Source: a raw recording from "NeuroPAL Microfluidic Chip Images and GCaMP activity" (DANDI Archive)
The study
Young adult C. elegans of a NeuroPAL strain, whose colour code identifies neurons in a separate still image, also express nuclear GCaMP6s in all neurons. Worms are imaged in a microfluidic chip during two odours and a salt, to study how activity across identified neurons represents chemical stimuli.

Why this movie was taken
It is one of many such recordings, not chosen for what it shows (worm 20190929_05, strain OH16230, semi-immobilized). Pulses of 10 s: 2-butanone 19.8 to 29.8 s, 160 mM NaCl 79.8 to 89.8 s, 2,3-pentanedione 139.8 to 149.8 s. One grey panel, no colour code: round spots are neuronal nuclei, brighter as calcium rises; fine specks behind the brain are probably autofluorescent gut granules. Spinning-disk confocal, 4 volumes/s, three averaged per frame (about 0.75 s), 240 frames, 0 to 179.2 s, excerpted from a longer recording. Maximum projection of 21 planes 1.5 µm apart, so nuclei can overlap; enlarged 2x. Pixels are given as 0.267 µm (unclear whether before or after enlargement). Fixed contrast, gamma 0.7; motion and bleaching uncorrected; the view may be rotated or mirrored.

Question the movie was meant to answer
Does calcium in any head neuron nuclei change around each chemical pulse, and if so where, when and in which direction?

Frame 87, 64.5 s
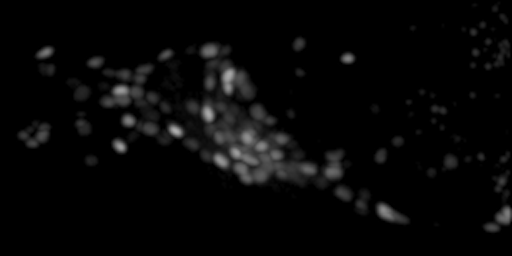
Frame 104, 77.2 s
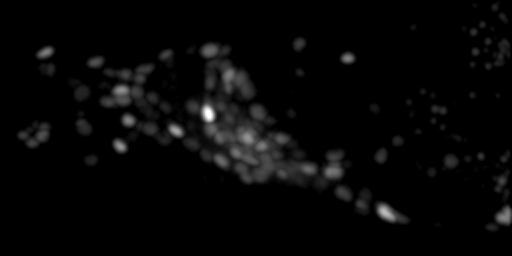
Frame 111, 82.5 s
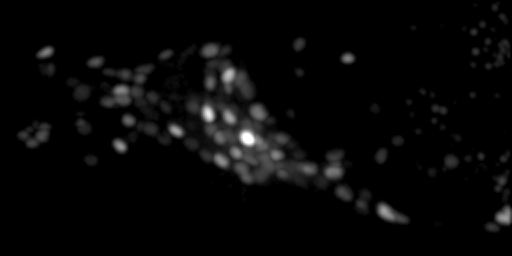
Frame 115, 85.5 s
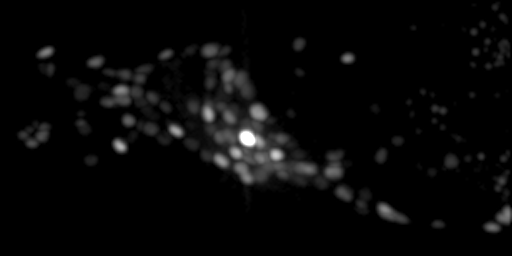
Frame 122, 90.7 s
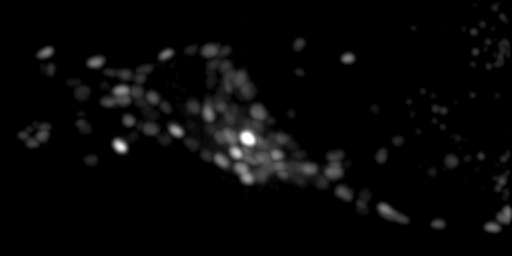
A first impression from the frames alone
Salt onset may have cut short a motor-like state: the only short bout is the one the salt pulse struck. By the notes and frames, the elongated cell was high from about 27 to 62 s and from about 97 to 132 s, roughly 35 s each, with no chemical for most of that time. The bout that began at about 71 s reached saturation by 75 s and collapsed from about 82.5 s, within 3 s of salt onset, after only about 11 s. Meanwhile ventral ganglion nuclei and tail-ward ventral-file cells rose. A chemosensory input that resets an ongoing internal state would link the two processes the notes treat as separate. Two complete bouts are too few to give a duration distribution, and a dorsal nucleus that often precedes these exits was already rising from about 75 s, so coincidence is possible.

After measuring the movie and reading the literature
Did salt cut a worm brain state short?
In this worm a brain-wide activity state ended as salt arrived, after only about 10 seconds, but signs of the coming end appeared before the salt, and in none of three sister worms did the state end at salt onset, although in all three it weakened or ended within about 12 seconds.

What could not be tested comes first: these movies hold no buffer-only switch and no neuron identities, and the source papers could not be read. The test that the onset-reset idea most needed came out against it: in 0 of 3 sister worms whose state was clearly on did it end within 5 s of salt.

The observation is real. The worm's head neurons alternate between two activity states. In one, an elongated nucleus behind the nerve ring and ventral-file nuclei are high; in the other, ventral-ganglion and tail-ward nuclei are high. Of three complete bouts of the first state, two lasted 35.2 and 33.0 s; the one struck by salt lasted 10.5 s. Its fall began at 81.0 s, the frame in which a salt-responsive nucleus first brightened, and it was steeper than the other three exits and than every sham interval in this movie. A control nucleus stayed flat and other nuclei rose, so neither motion nor bleaching explains it.

Cause is another matter. A dorsal nucleus that peaks at 4 of 4 exits was climbing five seconds before salt, with a lead inside the spontaneous range, although it also peaks without exits. In a sister with a similar elongated nucleus the state collapsed just before salt, so coincidence does occur. At about 14% exits per 5 s of ON time, one exit just after salt among five animals is unremarkable. An ordinary exit is therefore my preferred reading, at about 55%.

A slower effect remains open, at about 40%. All 4 of 4 animals clearly on fell below 0.4 within 12.4 s of salt. This exceeds random ON times after correction for the choice of window (p=0.0036; 0.032 without this movie), but nothing shows at 3-7.5 s. In two sisters the exit began at 7.5-9 s, before salt was removed. In the third it was incomplete: the state first rose, one anti-phase nucleus did not respond in the first 9 s, and the state returned. Two odour pulses arriving in the on state did not end it (0 of 2), too few to show salt specificity.

The nearest paper opened, PMC6158224, already argues that stimuli bias transitions between such states and warns that spontaneous transitions mimic responses. PMC6333676 shows salt increases inhibiting AIB, a possible but untested route. Projection, averaging and excerpting cannot create the short bout, but they limit latency to 0.75 s and leave few complete bouts.

Verdict: a genuine short bout; salt-onset reset not supported; a gradual salt effect on exit probability suggested in four animals only.

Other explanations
1. Salt raises the chance of ending over about 10 s, without an onset reset: about 40%. For: 4 of 4 animals clearly on fell below 0.4 by 4.9, 11.7, 12.4 and 10.2 s. Against random ON starts, p corrected over all windows from 3 to 15 s is 0.0036, and 0.032 without the main movie. In other4 and other5 anti-phase cells rise from about 7.5-9 s, before salt removal at 10 s, so removal is not needed to start the exit. Odour pulses arriving ON ended it in 0 of 2 cases within 11 s (other5, other4 butanone). NaCl upsteps inhibit AIB (PMC6333676). Against: no effect at 3-7.5 s (p=0.11-0.47; 0.46-0.88 without main); four animals, one pulse each; state cells chosen by position and loading; in other2 the composite first ROSE to 1.00 at 3.4 s, one anti-phase nucleus (178,154) did not rise in the first 9 s, and the state returned by 100 s; 2 odour trials are too few to show salt specificity; exits were sought only after seeing the data.
2. Abrupt salt-onset reset, as proposed: about 4%. Seen in 1 of 4 animals on.
3. Flow or valve switch alone: about 1%, not strictly tested. 0 of 2 ON odour switches ended it, and the 18 exits of all movies do not cluster before or just after pulse onsets (2 in the 5 s before, 2 in the 5 s after, 1.5 expected each).
4. Imaging artefact: under 1%. Maximum projection could merge nuclei, but three separated nuclei fall while others rise, and the bright sensory nucleus is about 46 px away. The three-frame average limits latency to 0.75 s, so fall-before-sensor cannot be settled. Excerpting cuts off the first and last bouts, so durations are under-sampled; it cannot make a 10.5 s bout.

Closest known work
Nearest: PMC6158224 (opened). Same: says responses of bistable AVA-type cells must be split by High/Low state and compared with unstimulated transitions; proposes that sensory input biases transition probability; describes RIV/SMDV/SMDD transients at transitions. Differs: isoamyl alcohol removal promoting entry and no response when AVA is High; here salt addition and exit. Left as new: only a possible salt-driven rise in exit probability, in 4 animals.
PMC6333676 (passages): NaCl increase inhibits AIB through ASEL glutamate and GLC-3; differs: AIB only, no state durations.
PMC13661047 (passages): AVA/RME anti-correlated clusters weakly correlated with stimulus onset, biased by sensory cells; differs: bacteria.
PMC6624016 (passages): end of the reversal command predictable ahead of time; no salt.
PMC13246447 (passages): stereotyped head-steering sequence around reversal ends; several classes contribute to termination.
PMC8570696 (search only): RIM lengthens reversals. Gordus et al. (odour and AIB/RIM/AVA states), cited in PMC6158224, was not opened.

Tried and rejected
PC1 alone as read-out: mixed with bleaching/drift in other3 and gut granules in other5; nuclei were hand-chosen and other3 dropped. other6 left out of the salt-drop test because it was already falling (0.44 at onset). Onset windows of 3-7.5 s: no group effect. Exits tied to valve timing in general: no clustering (p=0.45 for the 5 s before pulses). Residual-life products in a check are not used as p values: only 10 complete bouts, and they ignore how many exits were seen. An earlier thought that the sister exits follow salt removal was withdrawn: in other4 and other5 they begin at 7.5-9 s.

